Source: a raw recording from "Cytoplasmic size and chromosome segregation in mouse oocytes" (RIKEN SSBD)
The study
The authors artificially decrease or enlarge the cytoplasm of mouse oocytes, film them alongside controls, and examine the acentrosomal spindle (one without centrosomes) and the chromosomes during meiosis I.

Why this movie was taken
It is one of many raw recordings made to compare oocytes of different cytoplasmic size; the file name suggests it belongs with Figure 1C. Whether this oocyte is halved, doubled or a control was not recorded, nor was its stage at the first frame. Left panel: confocal fluorescence, a maximum projection of 11 planes 4 µm apart, so depth is lost. Green (EGFP) is probably spindle microtubules and magenta (mCherry) probably chromosomes; both are inferred. Right panel: transmitted light, middle plane only. There are 200 frames about 4.87 min apart, from 0 to 968.8 min; 27 are missing and black. The field is 53 µm wide (0.119 µm per pixel) and may not hold the whole cell. Jumps of the whole field are probably the microscope re-centring. Images are smoothed, with one fixed contrast per channel; bleaching is uncorrected, and a weak channel may show mostly background. The recording was not chosen for its content and may be uneventful.

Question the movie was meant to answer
How do the spindle and chromosomes behave over time in this oocyte, and does cytoplasmic size affect that behaviour?

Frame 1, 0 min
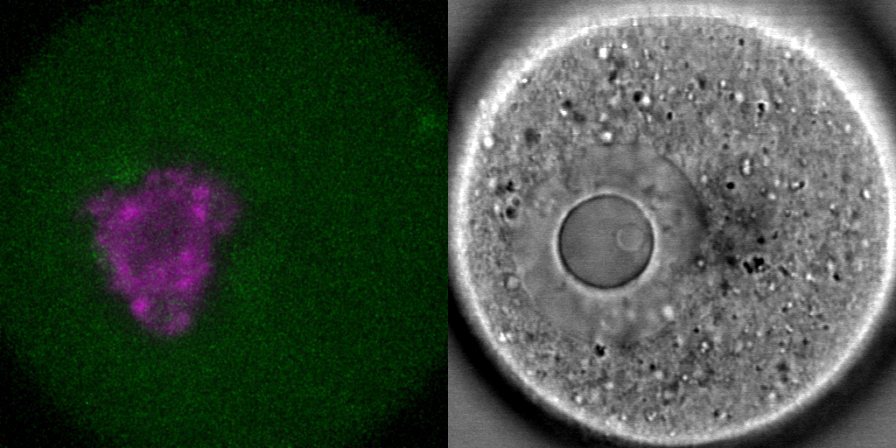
The oocyte is still held in prophase I, with its nucleus (the germinal vesicle) intact. Transmitted light shows a smooth, off-centre nucleus about 23 µm across, containing a large, round nucleolus with a small vacuole. The chromatin marker, probably on DNA or histones, gathers around the nucleolus and reaches outward in lobes. Its brightest clumps are probably pericentromeric heterochromatin, since the bivalents are not yet individually resolved.

The EGFP reporter is diffuse through the cytoplasm and about a quarter weaker over the chromatin, as expected if the envelope still excludes most tubulin or microtubule-binding protein. No spindle exists, but two or three faint brighter patches already lie along the edge of the nucleus, with another near the cortex. They are probably microtubules at acentriolar organizing centres.

In mouse oocytes generally, CDK1 activation dissolves the envelope, and microtubules then grow around the chromosomes from many such centres, helped by Ran-GTP. The resulting ball becomes bipolar, the bivalents align, and the spindle moves to the cortex before anaphase and polar body extrusion.

Cytoplasmic volume could alter the supply of spindle components and the concentration of nuclear factors released at breakdown, and so alignment and checkpoint strength. The cell measures about 51 µm in this transmitted-light plane but about 58 µm in the EGFP projection, which better captures its full width. A typical full-grown oocyte is 70–75 µm, so its cytoplasm was probably reduced, though the condition is unrecorded.

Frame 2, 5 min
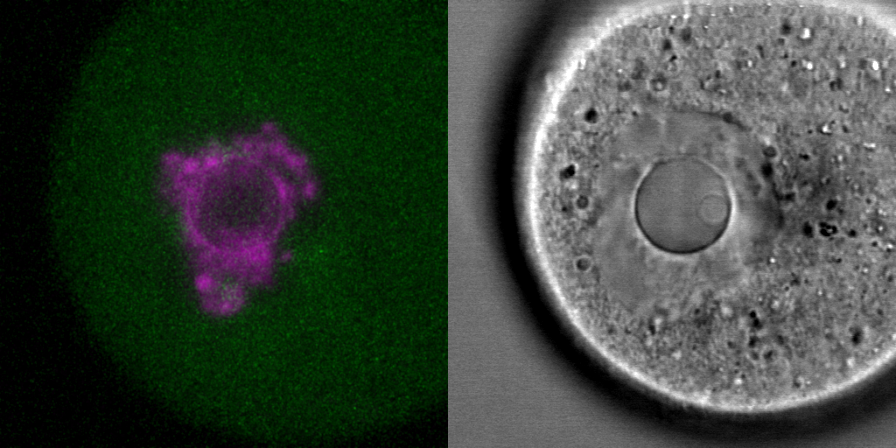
The oocyte is probably approaching nuclear envelope breakdown, the exit from prophase I arrest. The nuclear boundary has lost its smooth curve: it is now creased and angular on the side facing the bulk of the cytoplasm, and blurred against the granules below. In mouse oocytes, CDK1 phosphorylation of lamins and pore proteins loosens the envelope, and dynein pulls organizing centres out into ribbons along it (PMC4501430), which could also crease it. A small focus change could exaggerate the difference, but the nucleolus and its vacuole look the same, so the plane is similar.

The envelope still works as a barrier, because EGFP remains about a quarter weaker over the chromatin than in the cytoplasm around it, much as at 0 min. The chromatin has sharpened into beads and strands around a clear nucleolar void, consistent with ongoing condensation. The nucleolus keeps its size, about 11 µm, so its disassembly has not visibly begun.

Four EGFP patches now surround the excluded zone. They are probably microtubules at organizing centres around the nucleus; with exclusion intact, general leakage of the reporter is unlikely, and overlap with chromatin is expected in a projection. No spindle is present yet. The whole-cell shift is probably re-centring, since nucleus and cortex move together.

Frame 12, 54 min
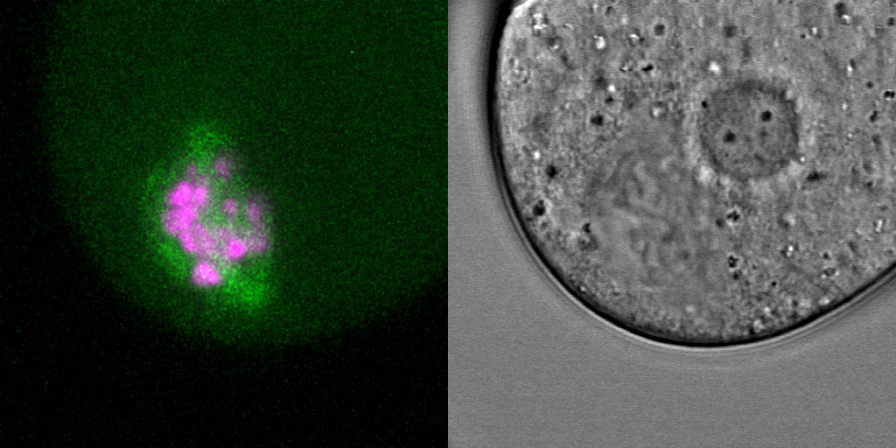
The oocyte has left prophase arrest and is building its first meiotic spindle. Its nuclear barrier fails between 15 and 19 min: EGFP is still excluded from around the chromatin at 15 min, but at 19 min the reporter is as strong there as in the cytoplasm. The nucleolus, still a faint sphere at 15 min, disappears in the same interval, while the surrounding chromatin collapses into a compact mass. In mouse oocytes, CDK1 drives both events, so the creasing at 5 min was probably an early step toward them.

The perinuclear EGFP patches brighten and crowd toward one side of the chromatin by 15 min, then mostly fade at 19 min, perhaps as their microtubules disassemble or scatter. Regrowth follows. By 44 min a bright shell surrounds the chromosomes, and at 54 min it is brightest at two roughly opposite ends. These are probably microtubules from several organizing centres, stabilized near chromatin by Ran-GTP; poles are not yet defined. The chromosomes have opened into a loose, ring-like cluster of separate bodies, probably bivalents pushed outward by the growing microtubules. No metaphase plate exists, and the assembly lies off-centre, where the nucleus was.

The round body beside it is not the nucleolus, since both coexist at 15 min; lacking chromatin signal, it is probably a cytoplasmic inclusion.

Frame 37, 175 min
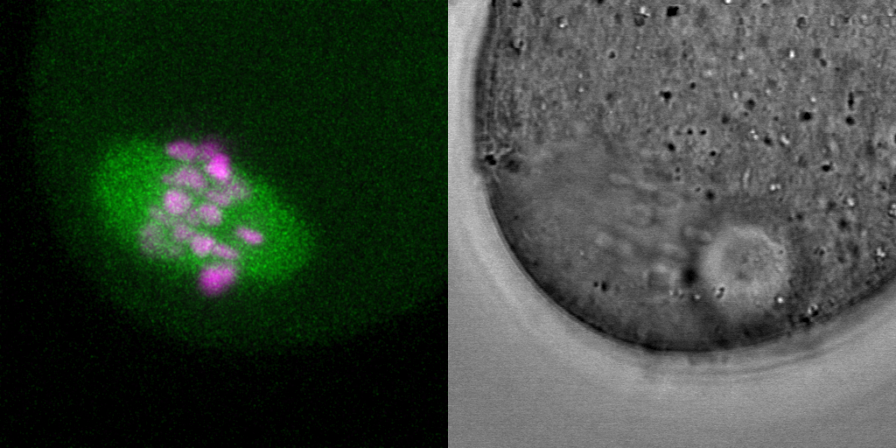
The oocyte has turned its microtubule mass into a bipolar spindle and is gathering its bivalents at the equator. Elongation comes first: by 92 min the EGFP mass stretches to nearly 30 µm, with chromosomes scattered almost from end to end and many along its edges. This fits microtubule sliding, probably by kinesin-5, which also pushes organizing centres apart. The spindle is longest, about 31 µm, near 107 min, then shortens to about 27 µm by 156 min while widening from about 13 to 15 µm into a more even barrel.

Congression proceeds during this shortening. Outlying bivalents still lie near the ends at 117 min but join a central band by 156 min, when most chromosomes lie within about 8 µm along the axis. Motors such as CENP-E and growing kinetochore attachments probably drive this; some bivalents now look drawn out along the axis, suggesting tension. The gain is not fully kept: by 175 min the band has loosened to about 11 µm, with one body toward one pole. Attachments are therefore probably still being released and remade, unless the plate has tilted in projection.

The spindle stays off-centre without clear migration. Its alignment alone cannot show an effect of cytoplasmic size.

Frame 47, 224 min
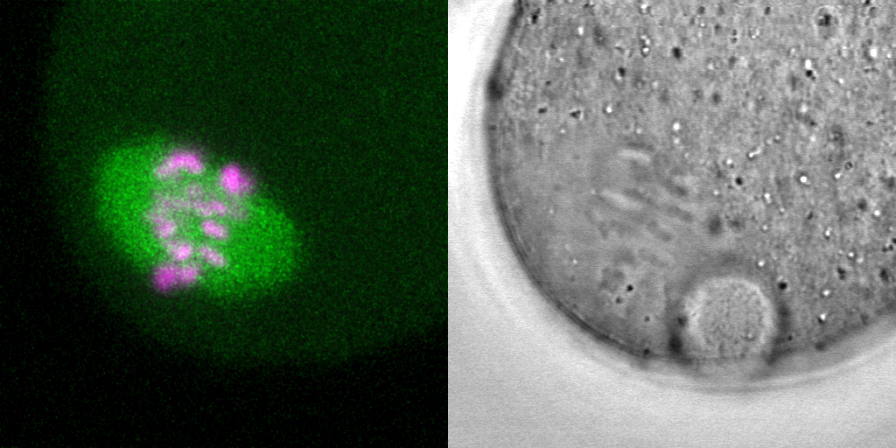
The oocyte is only modestly refining bivalent alignment within an already built spindle. Most chromosomes spread over about 10–11 µm along the axis from 175 to 195 min, then draw in to about 9 µm from 204 to 224 min. The body nearer one pole is no longer isolated. The plate is still loose, no tighter than at 156 min, and no homologues have separated. In mouse oocytes, such slow and reversible tightening accompanies repeated attachment, Aurora B/C-driven correction and kinetochore-fibre growth.

Several bivalents lie stretched parallel to the axis, also visible as rod-like pairs in transmitted light. This probably reflects homologous kinetochores pulled toward opposite poles, though kinetochores are unlabelled. The outermost chromosomes sit at the spindle's edge.

The EGFP barrel stays about 27–28 µm long, suggesting balanced assembly and sliding forces, and shows no clear migration. The inclusion, meanwhile, shifts about 6 µm relative to the spindle until it abuts the cortex, ending only about 3 µm farther from the spindle's middle. Cytoplasmic or actin-driven flow could carry it, though a slight roll of the cell could contribute.

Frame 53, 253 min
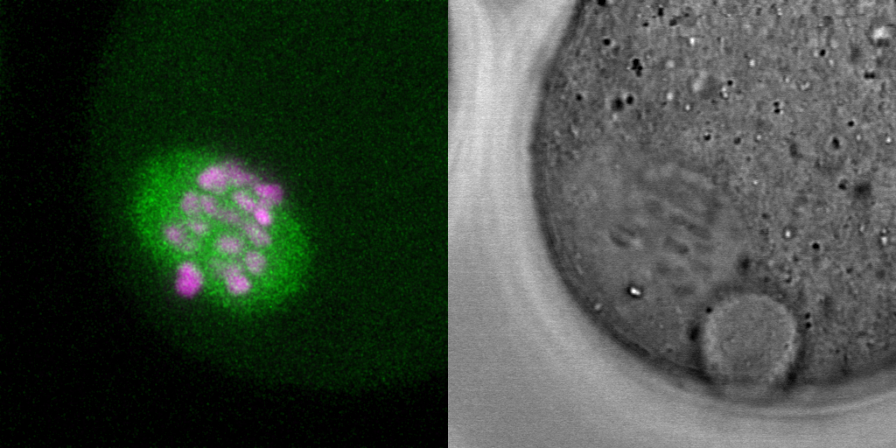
The oocyte remains in meiosis I before anaphase, with its bivalents loosely held around the middle of a spindle that is probably tilting. At 239–243 min the chromosomes outline an open ring filled with EGFP signal. By 253 min they cover about 11 µm along the axis, wider than at 224 min, while the spindle looks shorter (about 23 µm) and rounder. Projecting an obliquely viewed plate would produce all three changes; real shortening with partial loss of alignment is also possible. The 224 min narrowing may therefore partly reflect viewing angle rather than tighter congression.

Rod-like bivalents still lie parallel to the axis in transmitted light, and no two sets move apart, so homologues appear still joined and probably under tension. One body stays at the spindle's edge throughout. In mouse oocytes, an active spindle checkpoint restrains APC/C-driven separase activation during this period, but its activity is not visible here.

The nearer pole stays about 5 µm from the cortex, with no clear migration.

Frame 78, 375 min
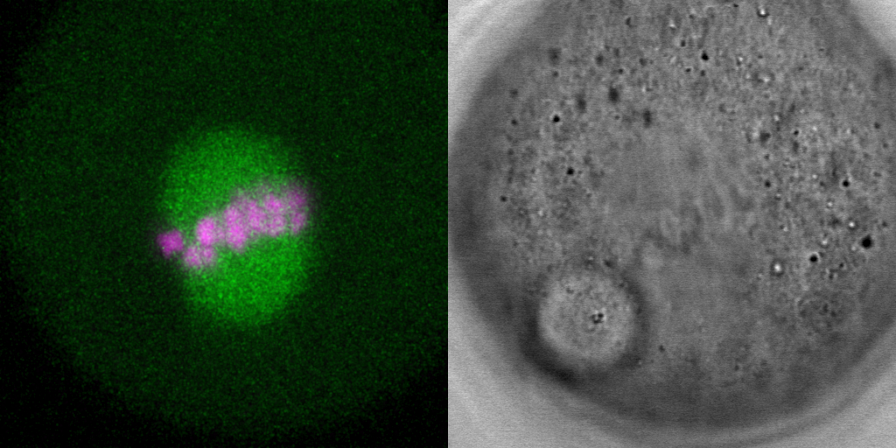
The oocyte has gathered its bivalents into its clearest metaphase plate so far, about six hours after its nucleolus disappeared. The chromosomes still scatter along the axis at 312 min, one of them well toward a pole, but rejoin by 336–355 min. By 375 min they form a tilted band about 5–6 µm thick. The spindle stays about 24 µm long, so the tightening probably reflects maturing, tension-bearing kinetochore attachments rather than a large remodelling of the barrel. A more side-on view also sharpens the plate, supporting tilt as part of the looseness at 253 min.

The plate spans the spindle's full width, with one bivalent just beyond its edge. No homologues separate, so anaphase has not begun.

The spindle seems to move inward: in projection its centre goes from about 16 µm from the cell's centre at 253–273 min to 6 µm. Rolling of the oocyte is the better explanation. Up to 273 min, the plane through the chromosomes shows granules almost to the cell's edge, as near the equator. By 375 min it shows them sharply only within about 24 µm of the centre, although the cell is still about 60 µm wide. The chromosomes therefore lie well above or below the equator, and the spindle probably remains eccentric, now beneath the cortex facing or opposite the objective.

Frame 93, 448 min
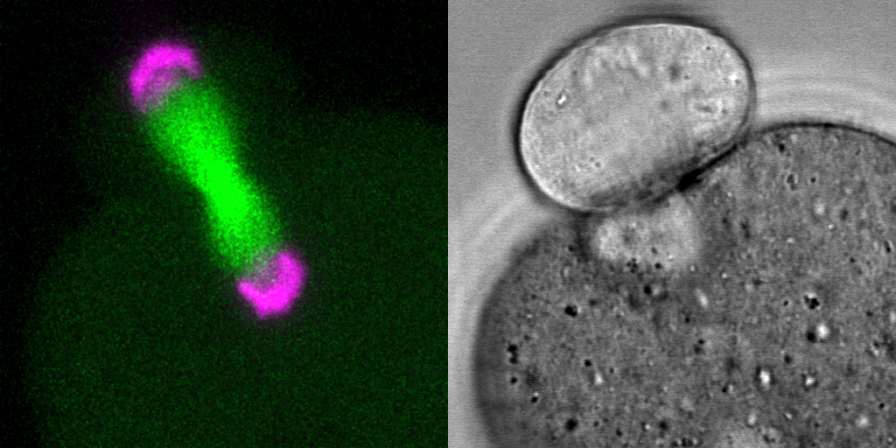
The oocyte has passed anaphase I and is pinching off its first polar body. Bivalents still hold a loose plate at 424 min, about 6.7 hours after the nucleolus vanished. At 429 min two chromosome sets already lie about 13 µm apart within a barely elongated spindle, so homologues separated in less than five minutes. This synchrony fits checkpoint release, with APC/C activating separase to cut arm cohesin.

Anaphase B follows at once. By 434 min the sets are about 26 µm apart while the spindle lengthens and slims, and a rounded, granule-poor protrusion has formed over its outer end. The sets then stay at 27–29 µm and compact into bright crescents. By 448 min the EGFP-labelled spindle narrows to about 5–6 µm at a brighter waist, probably as the cleavage ring bundles midzone microtubules. No lagging chromosome is visible, though this cannot prove correct chromosome number.

The protrusion first appears inside the cell's projected outline, so it rises from the cortex facing or opposite the objective. The spindle therefore probably lay beneath that cortex already, and its central position in projection does not show failed migration. In mouse oocytes, spindle movement after anaphase onset pushes out such a protrusion, and furrowing before it forms gives larger polar bodies (PMC7341875). That is one possible reason for this large polar body, about 28 by 20 µm; reduced cytoplasm is another, but one oocyte of unrecorded condition cannot test this.

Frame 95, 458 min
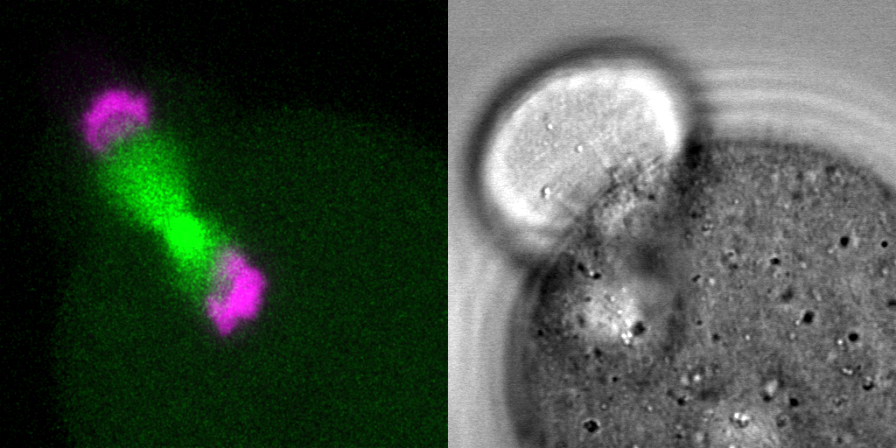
The oocyte is moving from anaphase into telophase I, condensing its central spindle into what is probably a midbody as the cleavage neck closes. The brightest EGFP zone shortens from about 9 to 5 µm and becomes a sharp knot near the polar body's base. Overlapping antiparallel microtubules are probably being crosslinked there, for instance by PRC1 and centralspindlin, though neither is labelled. The outer half-spindle dims, suggesting that its less stable microtubules are disassembling.

The chromosome sets draw closer in projection, from about 28 to 25 µm. Nearly all the loss is on the oocyte side, where knot-to-chromosome distance falls from about 12 to 9 µm, while the polar-body side stays near 16 µm. Uniform tilt would shorten both sides, so the inner half probably shortens or bends. The retained set also becomes more irregular, perhaps rotating or loosening.

Microtubules still bridge the neck, so abscission is not evident. Focus has changed around the polar body, so its size cannot be compared.

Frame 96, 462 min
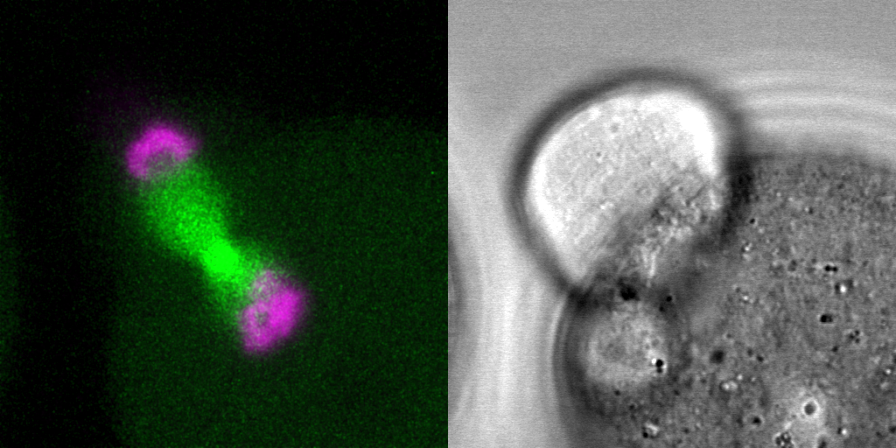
The oocyte continues telophase I, still joined to its polar body by a narrow microtubule bridge. The EGFP knot remains compact at the neck, with the half-spindles still connected on both sides, so the midzone is probably stably crosslinked and abscission is not evident.

The chromosome sets draw slightly closer, from about 25.5 to 23.5 µm. The change is too small to assign to one side, because the share on each side depends on which point of the bright knot is taken as its middle. Gradual disassembly of both half-spindles would fit, but the transmitted-light plane also changes, so a small roll of the cell could explain it.

The polar-body set remains a compact cap, whereas the retained set shows small gaps, perhaps a ring seen obliquely or early loosening. In mouse oocytes, chromosomes normally stay condensed and enter meiosis II without rebuilding a nucleus; no second spindle is visible yet.

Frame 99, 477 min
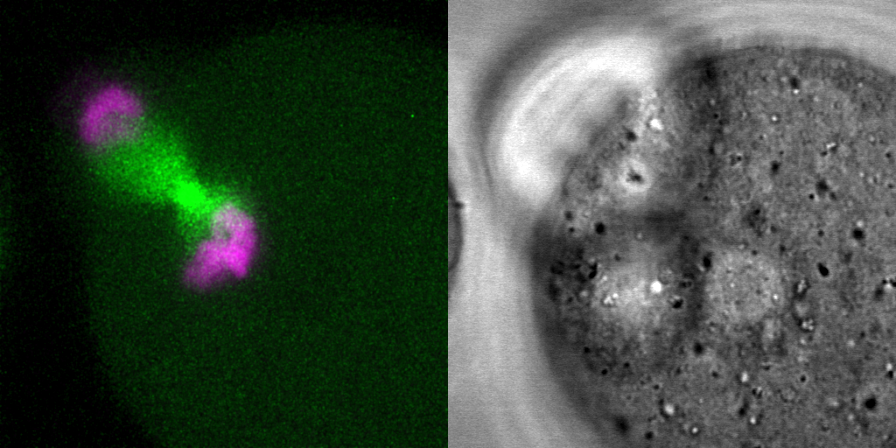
The oocyte continues telophase I, gradually dismantling the spindle on both sides of a bridge that still joins it to the polar body. The outer half-spindle dims and frays, while the EGFP knot at the neck stays brightest, though somewhat weaker. Crosslinked midzone microtubules probably outlast the less stable ones around them; bleaching may add to the dimming. The bridge is unbroken, so abscission is not evident.

The chromosome sets come from about 23.5 to 21 µm apart, with both sides shortening slightly. The spindle axis also turns by several degrees and different cytoplasm comes into focus, so cell rolling may explain much of this. It probably also explains the polar body's smaller, blurred outline, rather than retraction.

The retained set changes most, opening from a compact mass into a bent arm and loop about 10 µm long, probably by loosening or turning as its microtubules release. It has no new EGFP array around it, so a meiosis II spindle is not yet visible.

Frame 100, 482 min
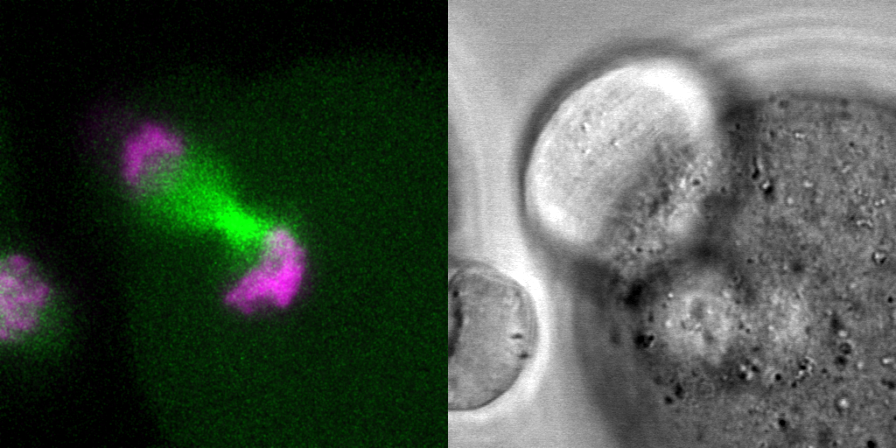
The oocyte remains in telophase I, with little net change over these five minutes. The EGFP knot still bridges the neck, so abscission is not evident and its microtubules are probably stably crosslinked. The chromosome sets come only about 1 µm closer in projection (roughly 21 to 20 µm) as the axis turns by several degrees, so cell rolling could account for it.

The retained set closes from a bent arm and loop into a solid wedge beside the inner half-spindle. The opening seen at 477 min was therefore probably partly viewing angle rather than lasting loosening. No meiosis II spindle is visible.

The polar body, back in focus, measures about 26 by 20 µm, confirming that it has not retracted. Its granules gather near the neck, leaving the outer cytoplasm clear, perhaps through exclusion by the spindle or cortical actin.

A separate round body about 17 µm across, carrying both markers, enters beside the oocyte. It is probably a neighbour's polar body, though its origin is unseen.

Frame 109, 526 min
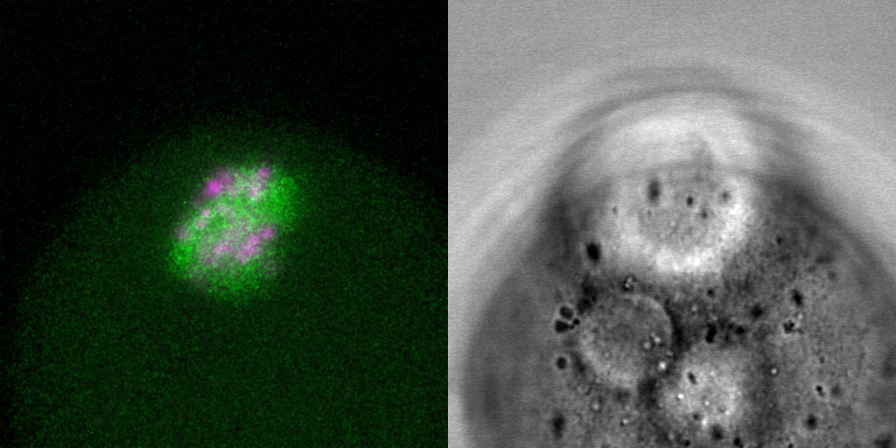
The oocyte has probably left telophase I and begun building its meiosis II spindle without rebuilding a nucleus. The bridge goes first: the bright EGFP knot at 487 min shrinks to a faint thread by 497 min and is gone by 511 min. The midzone microtubules have therefore disassembled or rolled out of view; abscission itself would need a membrane marker.

By 511 min the retained chromosomes have opened around a rounded EGFP mass about 12 µm across, clearly separate from the polar-body set. This resembles the early meiosis I assembly at 54 min. In mouse oocytes, falling APC/C activity and recovering CDK1 drive such regrowth, with Ran-GTP helping around chromatin.

At 526 min chromosomes are scattered over one mass of about 15 µm with no clear poles or plate. The cell has rolled, leaving the polar body blurred near the top, so its chromatin may overlap the oocyte's in projection. Part of this larger, looser mass may therefore belong to the polar body.

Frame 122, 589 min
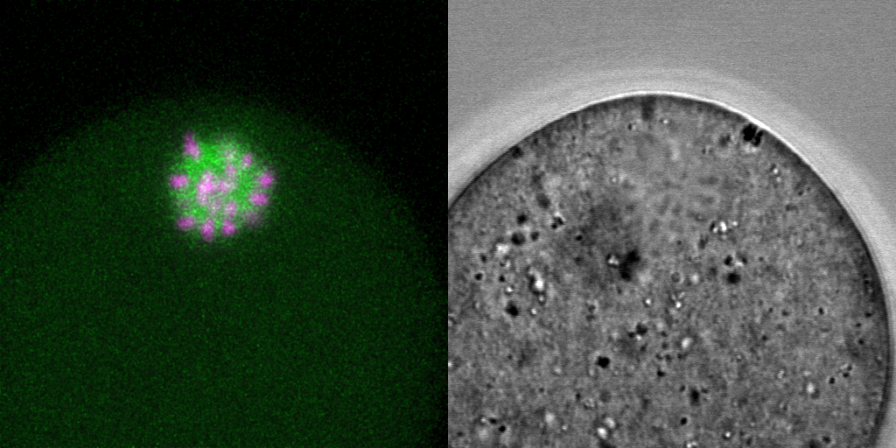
The oocyte is organizing its chromosomes around a compact meiosis II spindle, with no nucleus in between. At 536 min the single mass resolves into two sets about 14 µm apart, supporting the earlier suspicion that polar-body chromatin overlapped the oocyte's. The dimmer set keeps moving away across the projected oocyte, lying about 26 µm off at the edge of the view at 540 min and gone by 545 min. The polar body was therefore probably carried over the oocyte's face and out of view as the cell rolled. Short chromosome-like bodies now appear in transmitted light within the oocyte's cytoplasm, so the remaining set is the oocyte's.

The chromosomes then settle into a persistent rosette about 13 µm across, many at its rim and several inside, over a rounded EGFP mass. By 589 min their radial pattern probably reflects a prometaphase or metaphase II spindle seen nearly end-on; a ball without defined poles is the alternative. Kinetochore attachments and outward polar forces could produce this arrangement. Sister chromatids show no separation.

The cortex's curvature suggests a diameter near 57 µm after polar body loss, so the oocyte remains small.

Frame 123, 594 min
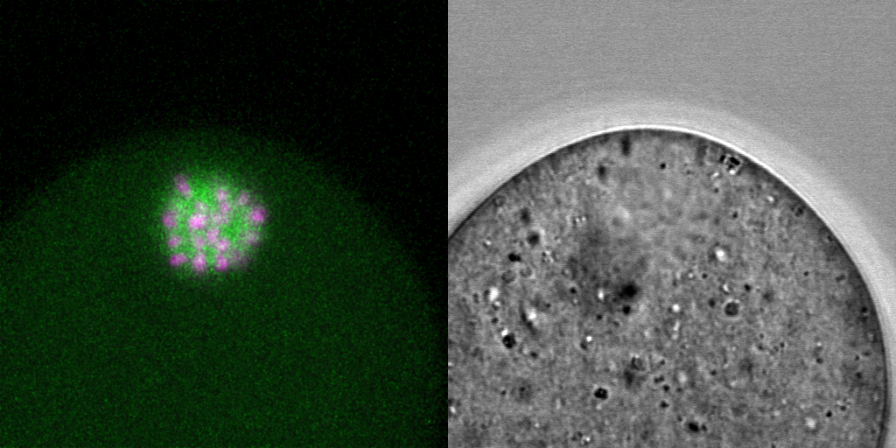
The oocyte keeps its meiosis II chromosomes in nearly the same arrangement, so this interval shows no new stage. The rosette remains about 12–13 µm across over the rounded EGFP mass and about 5 µm from the cortex in projection. It moves with the cortex by about 4 µm, as expected from re-centring rather than spindle migration.

About 18 bodies can be separated at both times, and after allowing for the shift nearly all have a partner within a micrometre, typically about half a micrometre away. The rod at the edge nearest the cortex and the row at the opposite rim keep their places; small changes in position or brightness elsewhere could come from a slight roll, since the transmitted-light focus also changed. A count of 18 fits the 20 dyads of a normal mouse oocyte with some overlapping, but cannot prove a correct number.

Stable positions suggest microtubule anchoring, probably through kinetochores. Sister chromatids show no separation, and an end-on plate still cannot be distinguished from an unpolarized ball.

